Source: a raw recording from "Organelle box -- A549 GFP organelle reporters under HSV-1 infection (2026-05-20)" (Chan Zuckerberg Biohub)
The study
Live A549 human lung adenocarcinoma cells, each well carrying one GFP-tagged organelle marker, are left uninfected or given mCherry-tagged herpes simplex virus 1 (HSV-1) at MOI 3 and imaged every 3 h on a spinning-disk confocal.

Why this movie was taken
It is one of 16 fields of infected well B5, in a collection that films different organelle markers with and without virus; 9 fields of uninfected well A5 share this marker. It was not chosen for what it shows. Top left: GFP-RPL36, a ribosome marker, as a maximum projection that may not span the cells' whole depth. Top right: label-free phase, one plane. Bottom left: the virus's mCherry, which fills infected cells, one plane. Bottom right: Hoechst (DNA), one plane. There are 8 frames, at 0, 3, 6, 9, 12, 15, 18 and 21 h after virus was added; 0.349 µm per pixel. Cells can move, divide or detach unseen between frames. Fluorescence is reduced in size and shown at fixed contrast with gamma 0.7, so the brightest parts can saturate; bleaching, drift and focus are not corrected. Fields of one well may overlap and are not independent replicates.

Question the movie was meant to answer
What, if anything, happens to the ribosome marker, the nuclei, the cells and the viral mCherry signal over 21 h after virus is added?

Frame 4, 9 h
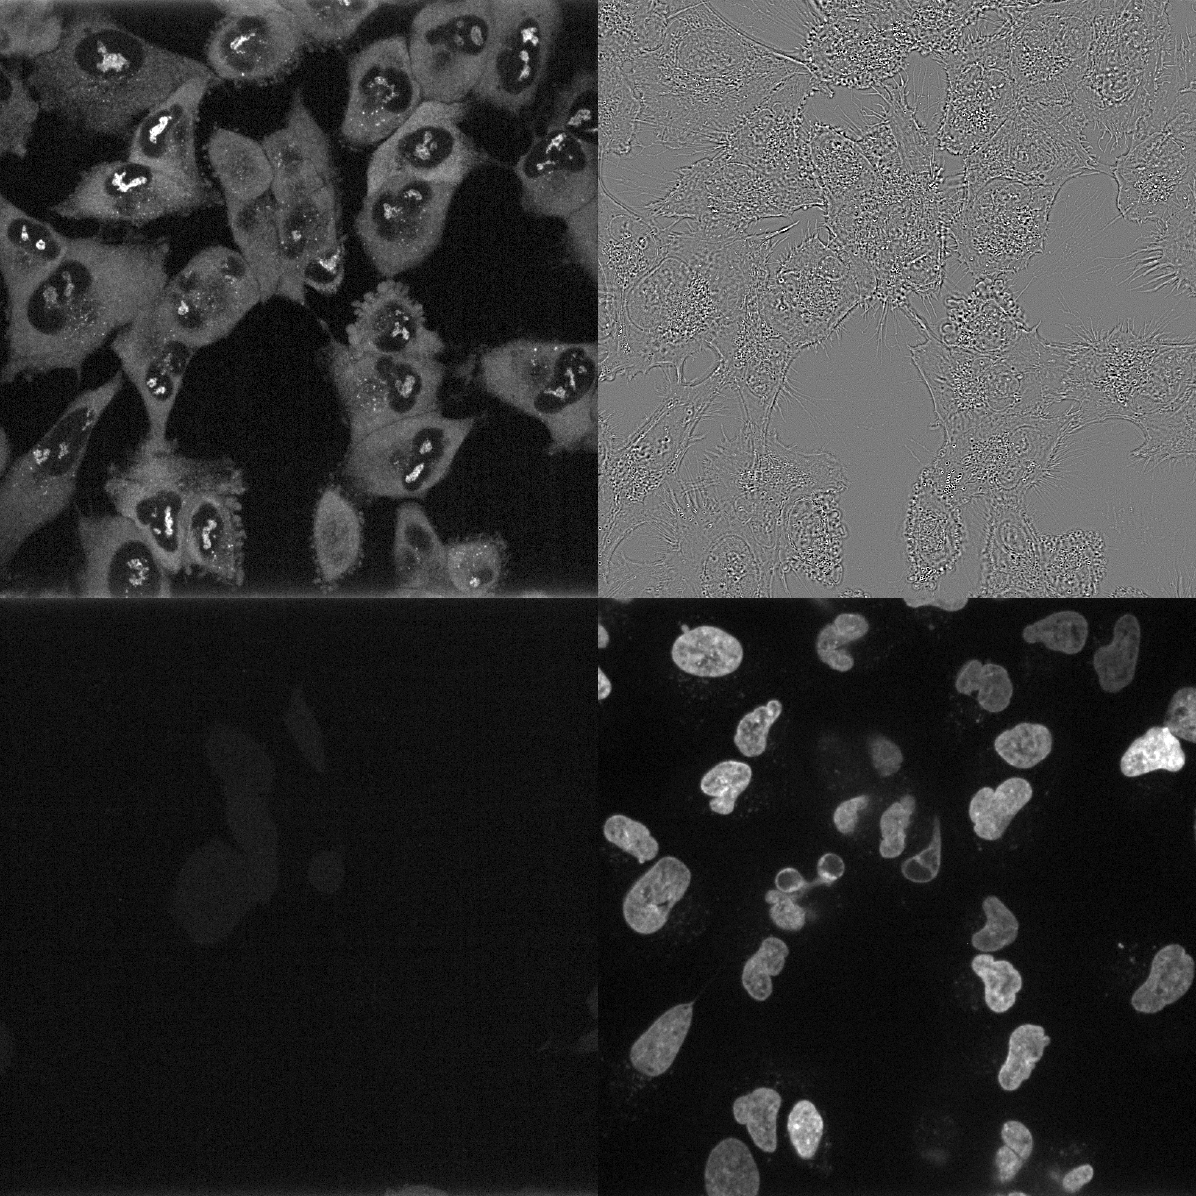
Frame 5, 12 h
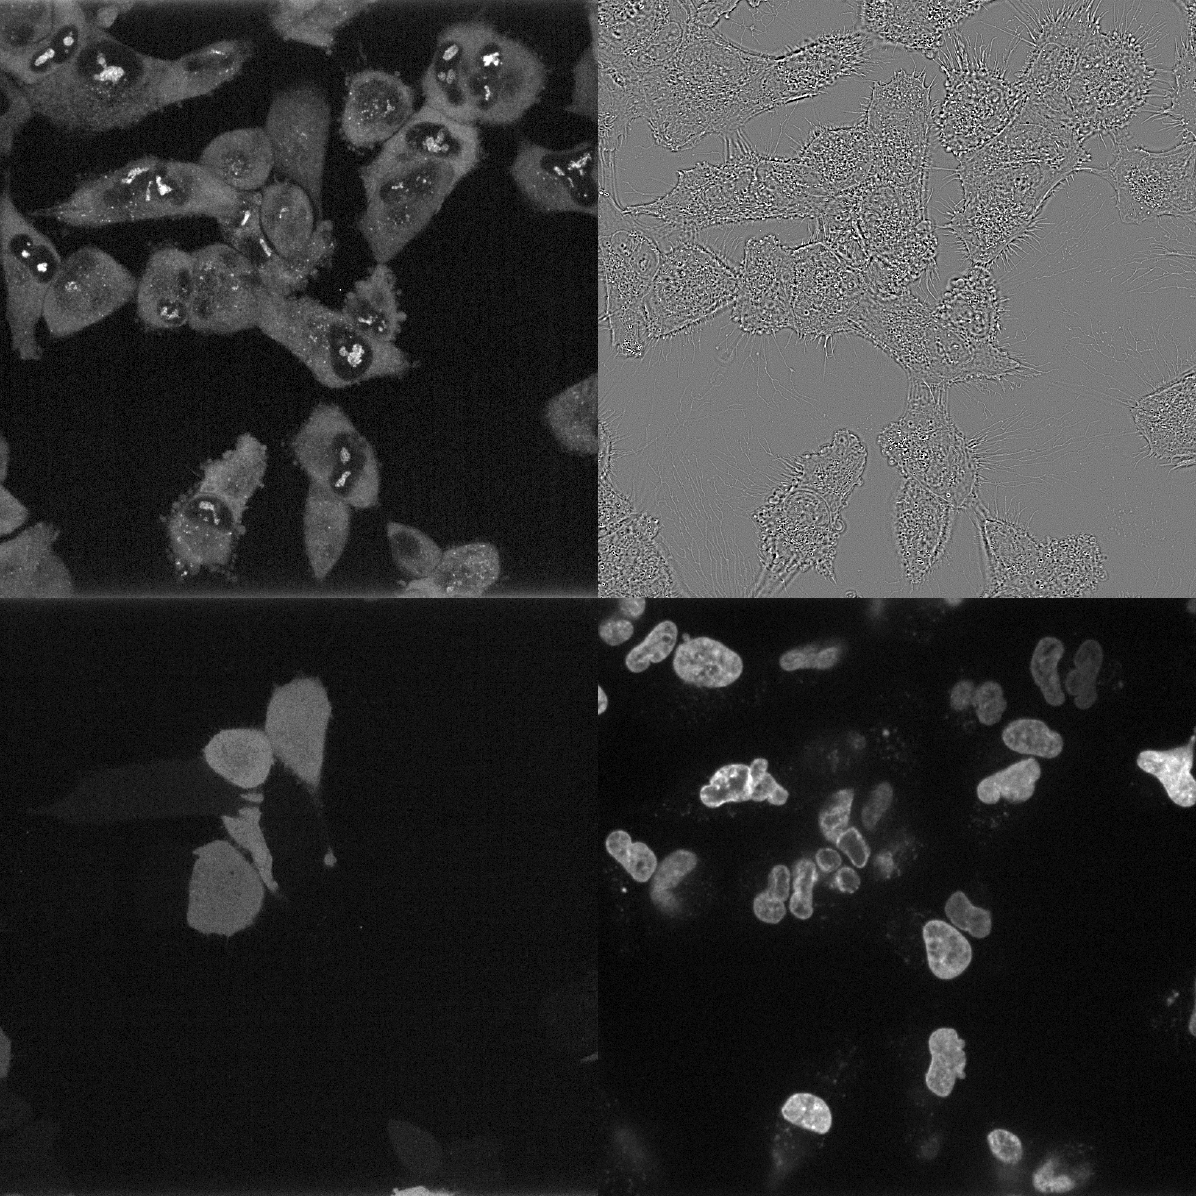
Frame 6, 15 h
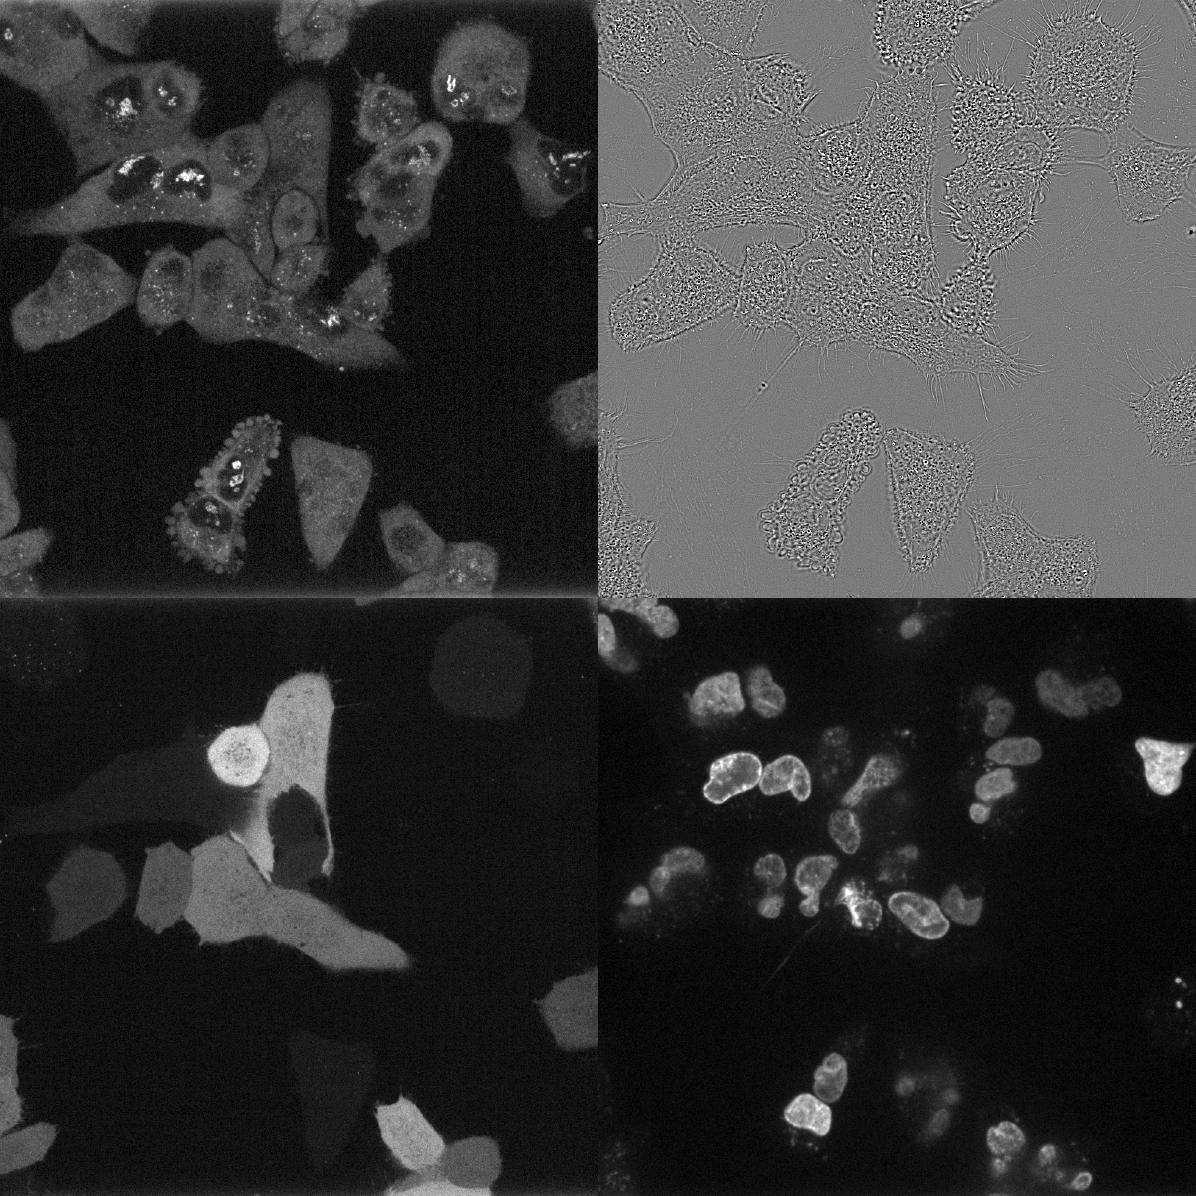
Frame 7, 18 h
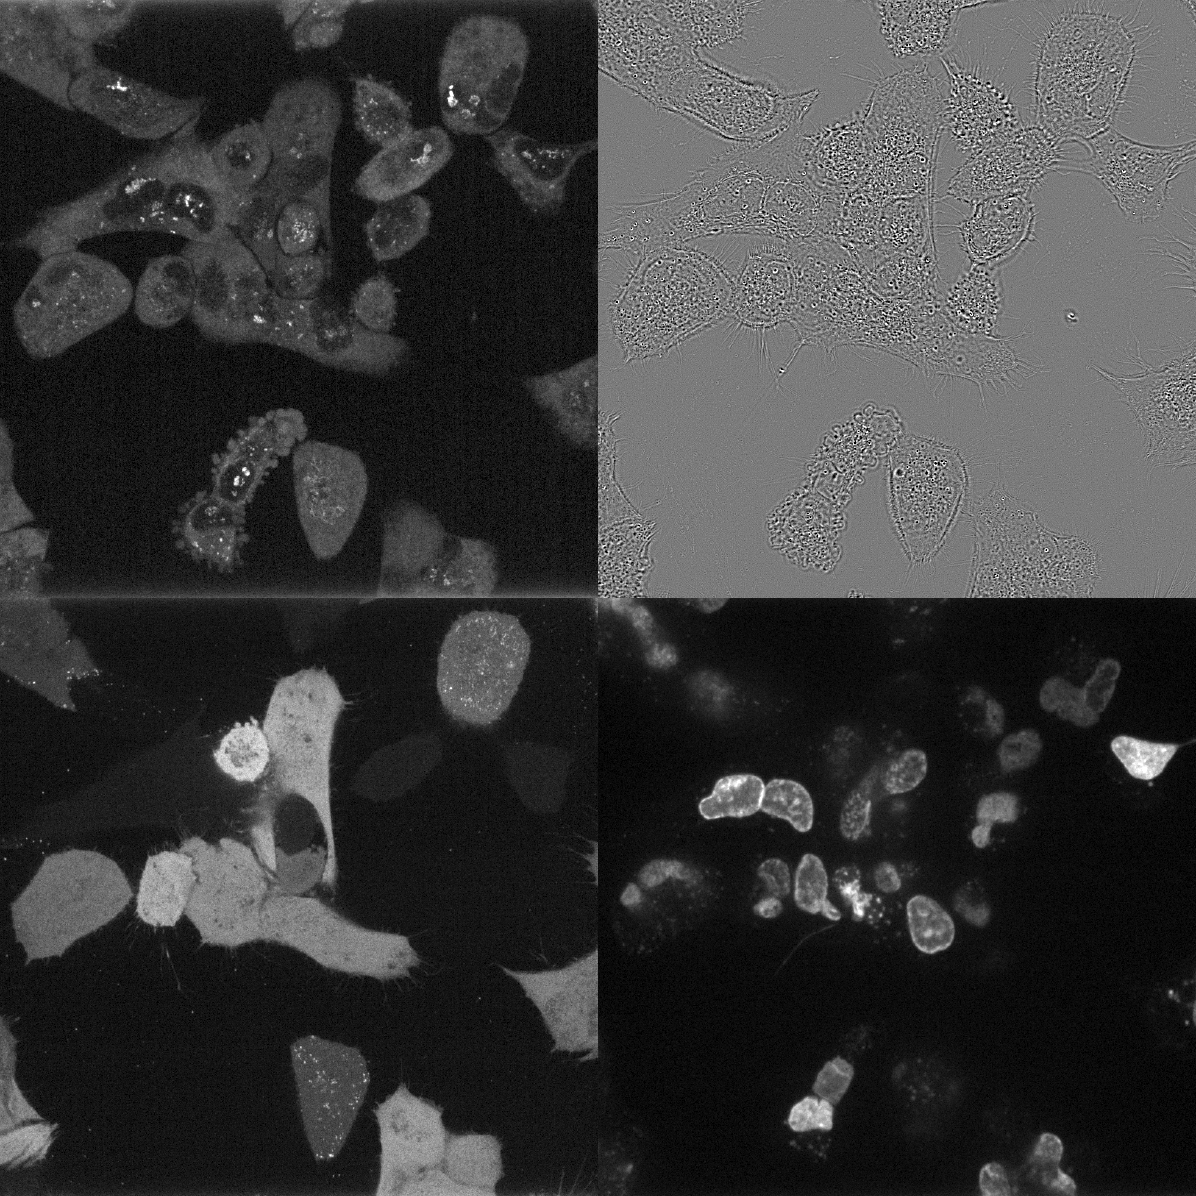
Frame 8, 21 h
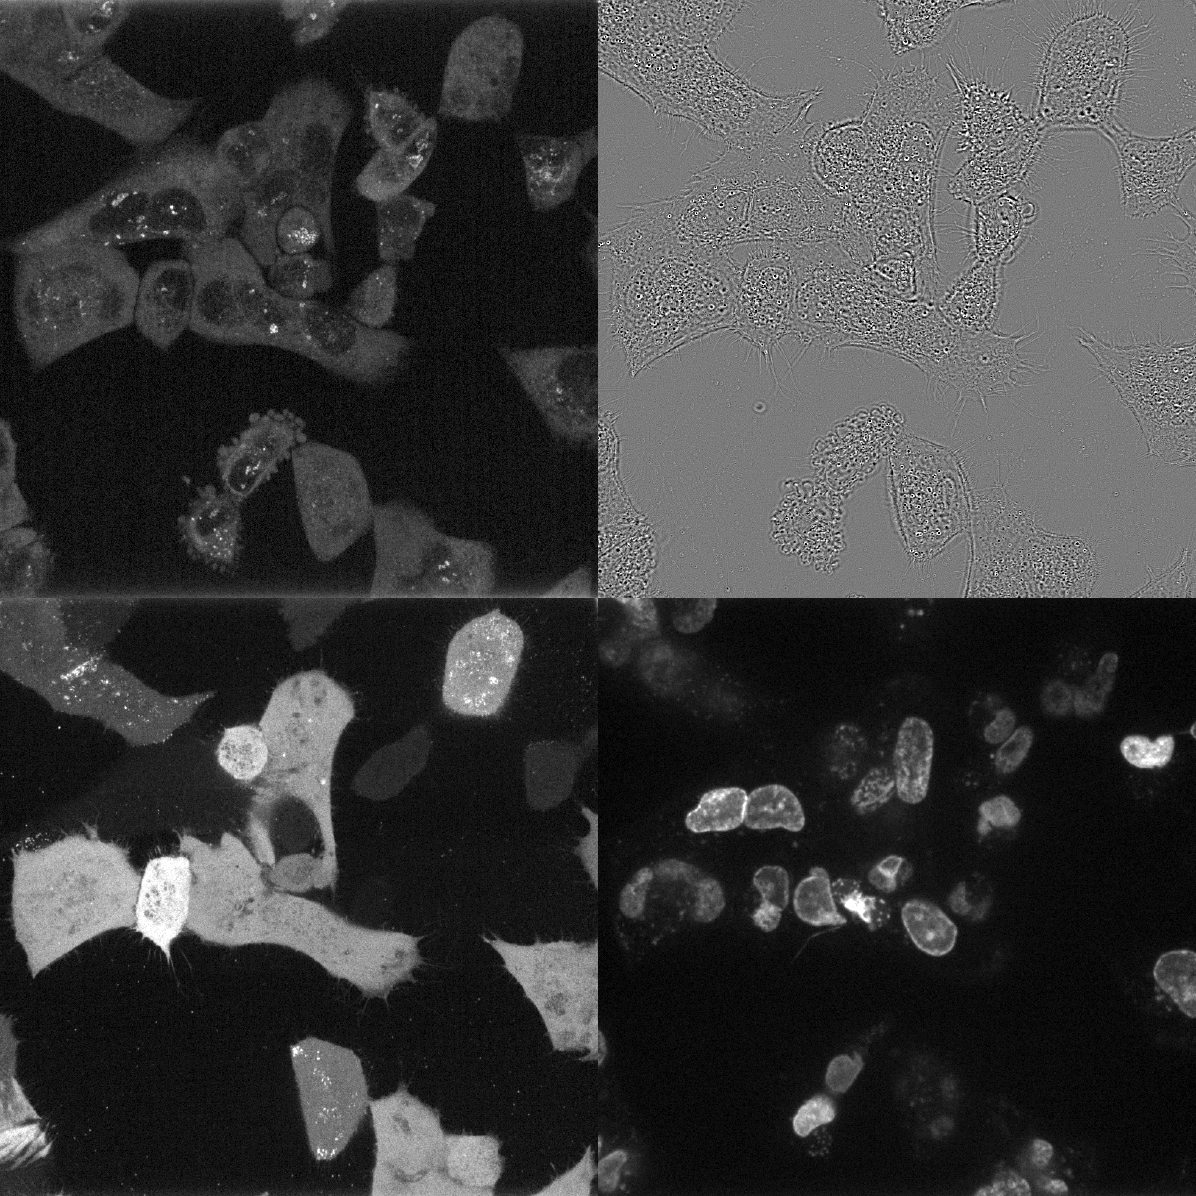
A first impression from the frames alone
Nuclear remodelling advances while the viral reporter stays near background for about 9 h. Seen: from 12 to 21 h this cell keeps faint mCherry while touching very bright cells. Its two nuclei have bright Hoechst rims around dark interiors, and its nucleolar RPL36 goes from bright to small scattered pieces by 18 h. Known: chromatin displacement accompanies HSV-1 replication compartments. Inference: nuclear takeover and reporter accumulation can separate, through stalled late expression, a reporter-deficient genome, or strong translation shutoff. Its neighbours reach high mCherry in 3-6 h, so simple lateness explains the whole run poorly.

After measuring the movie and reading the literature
Virus remodels nuclei while its reporter stays dim
In one two-nucleus cell, and measurably in one cell of a sister field, DNA gathered at the nuclear edge as it does in herpes infection while the virus's red reporter stayed low for hours and most equally dim cells brightened; this is probably the known cell-to-cell variation in how infection proceeds.

The tests that would settle the cause, a stain for viral DNA or replication protein and a 3D stack, cannot be run on this film. What follows separates what is seen from what is inferred.

Between 9 and 12 h two one-nucleus cells came to share one outline holding two touching nuclei. Fusion is inferred; large multinucleate cells appear in a sister field. From 12 h the cell carries mCherry evenly at about twice background. Net signal was 5.6, 6.9, 5.8 and 7.8 at 12, 15, 18 and 21 h, and 5.0-6.8 after matching for scatter. Three nearby cells near background at 12 h reached about 90-140. Among 21 linked dim regions the median rise was 2.5-fold in each of the first two steps; this cell was flat, though in the last step it rose like the rest. Because it spread, total reporter about doubled by 18 h: output was slow, not stopped.

By 15 h the edge-to-centre DNA ratio was 1.77 and 1.28, above the 99th percentile of 363 control nuclei (1.24); the second nucleus only just. A joint mask shows no excess at 12 h and a fall after 15 h, so the rim does not keep advancing. RPL36 nucleoli broke from two large bodies into many small pieces and faded more than controls.

The pattern with a measured rim occurs in one further cell, in one of three other infected fields: field_B_5_15, rim 1.72 at 12 h, reporter flat from 15 h. Two cells in field_B_5_0 look similar by eye. All fields share one well.

Several counts speak against a special state. Of nuclei with background-level reporter, 8 of 37 at 12 h and 3 of 19 at 15 h already had rims, so chromatin change before reporter may be the normal order. At 21 h only 1 of 10 low-reporter nuclei was rimmed, this one. Another low, flat cell had no measured rim.

The best reading is ordinary heterogeneity, with low output plus twofold dilution by spreading or fusion. Lateness, or a brief leak from a bright neighbour, remain possible. The first reader's mechanisms (stalled late expression, reporter-deficient genome, translation shutoff) cannot be separated, and the record does not name the promoter.

The nearest paper, PMC12153267, found replicated viral genomes in sorted cells low in late protein; PMC6832731 describes the rim. What is left as new is only the live sequence, in two measured cells.

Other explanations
1. Late or slower infection, with chromatin change normally preceding reporter: about 18%. For: the 8 of 37 and 3 of 19 rimmed background-level nuclei. Against: equally dim cells at 12 h mostly rose strongly by 18 h; the film ends at 21 h, so a later rise is not excluded.
2. Dilution by fusion or spreading as main cause: about 8%. Two cells become one outline and area rises, but the effect is about twofold against a 10-fold or larger gap to bright neighbours in this cell's case.
3. Reporter passed from a bright neighbour by a brief connection at 9-12 h: about 6%; it predicts the step and plateau and cannot be excluded for the main cell. Scatter alone is excluded: 1-3 units close to bright cells, and the distance-matched difference remains 5-7. The field_B_5_15 cell has no touching bright neighbour in view at 12-15 h, but lies at the image edge.
4. Missed mCherry plane: about 2%; the Hoechst plane is sharp, but the mCherry is one plane and no stack was available.
5. Non-viral chromatin change (pre-apoptotic or stress): about 4%; nuclei enlarge (3733 to 4679 px) and the cell spreads.
6. Reporter-deficient genome: about 2%; reporter is present though weak, not testable.

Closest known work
Nearest: PMC12153267 (passages read): HeLa cells, Venus on late Us11, MOI 5, 24 h; 25% of cells express an immediate-early reporter without the late one; sorted late-low groups contain increasing viral genome copies but hardly any progeny. Same: infection progressed in the nucleus with low reporter. Different: sorted, fixed-time groups; no chromatin rims and no single cell followed in the passages read.
PMC6832731 (passages read): live Vero and B cells, EYFP-ICP4 with Hoechst or H2B; chromatin margination is concurrent with replication compartment growth. Same: the rim. Different: no reporter-low cells in the passages read.
PMC6570482 (passages read): live ICP4-YFP and single-cell RNA; timing and rate vary, abortive cells, later infection peaks at 8 and 11 h. Different: no rims in the passages read.
PMC10374626 (passages read): multiplexed imaging including A549; abortive low, secondary intermediate and high expression classes. Fixed cells.
PMC7948757 (passages read): four stages by ICP0/gC reporters, wide mix of stages at one time.
PMC10901367 (passages read): early and late reporters followed in single drops.
PMC3019417 (abstract only): nucleolar proteins redistribute in HSV-1 infection; RPL36 not mentioned.
Left as new: only the live sequence of rimmed nuclei with a flat low reporter, in 2 measured cells.

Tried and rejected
Pooled rim against mCherry: weak positive correlation at 12-18 h (rho 0.34-0.37), none at 21 h (0.01); segmentation loses out-of-focus nuclei, so not used as proof. Bright cells are not all rimmed: 17 of 28, 18 of 33, 18 of 43 and 18 of 47 exceed the control 95th percentile at 12-21 h, so rim is an imperfect sign of infection stage. Low-reporter nuclei above it: 11 of 49, 6 of 30, 4 of 18, 1 of 10. Most low rimmed nuclei at 12 h were not followed. Hand-placed squares drifted onto bright cells (21 h; thin cell) and were replaced by masks.
Data form: Hoechst and mCherry are single planes, so tilt or focus can change a rim index, and one of the two rim methods weakens the effect after 15 h. RPL36 is a maximum projection that may not span the cell, so the count of nucleolar pieces and the shared GFP outline could be affected; the shared outline is also seen in single-plane mCherry. Gamma was undone; the brightest nucleoli saturate. Frames 3 h apart hide the fusion event and any brief connection. None of these readily produces a flat mCherry level beside rising neighbours.

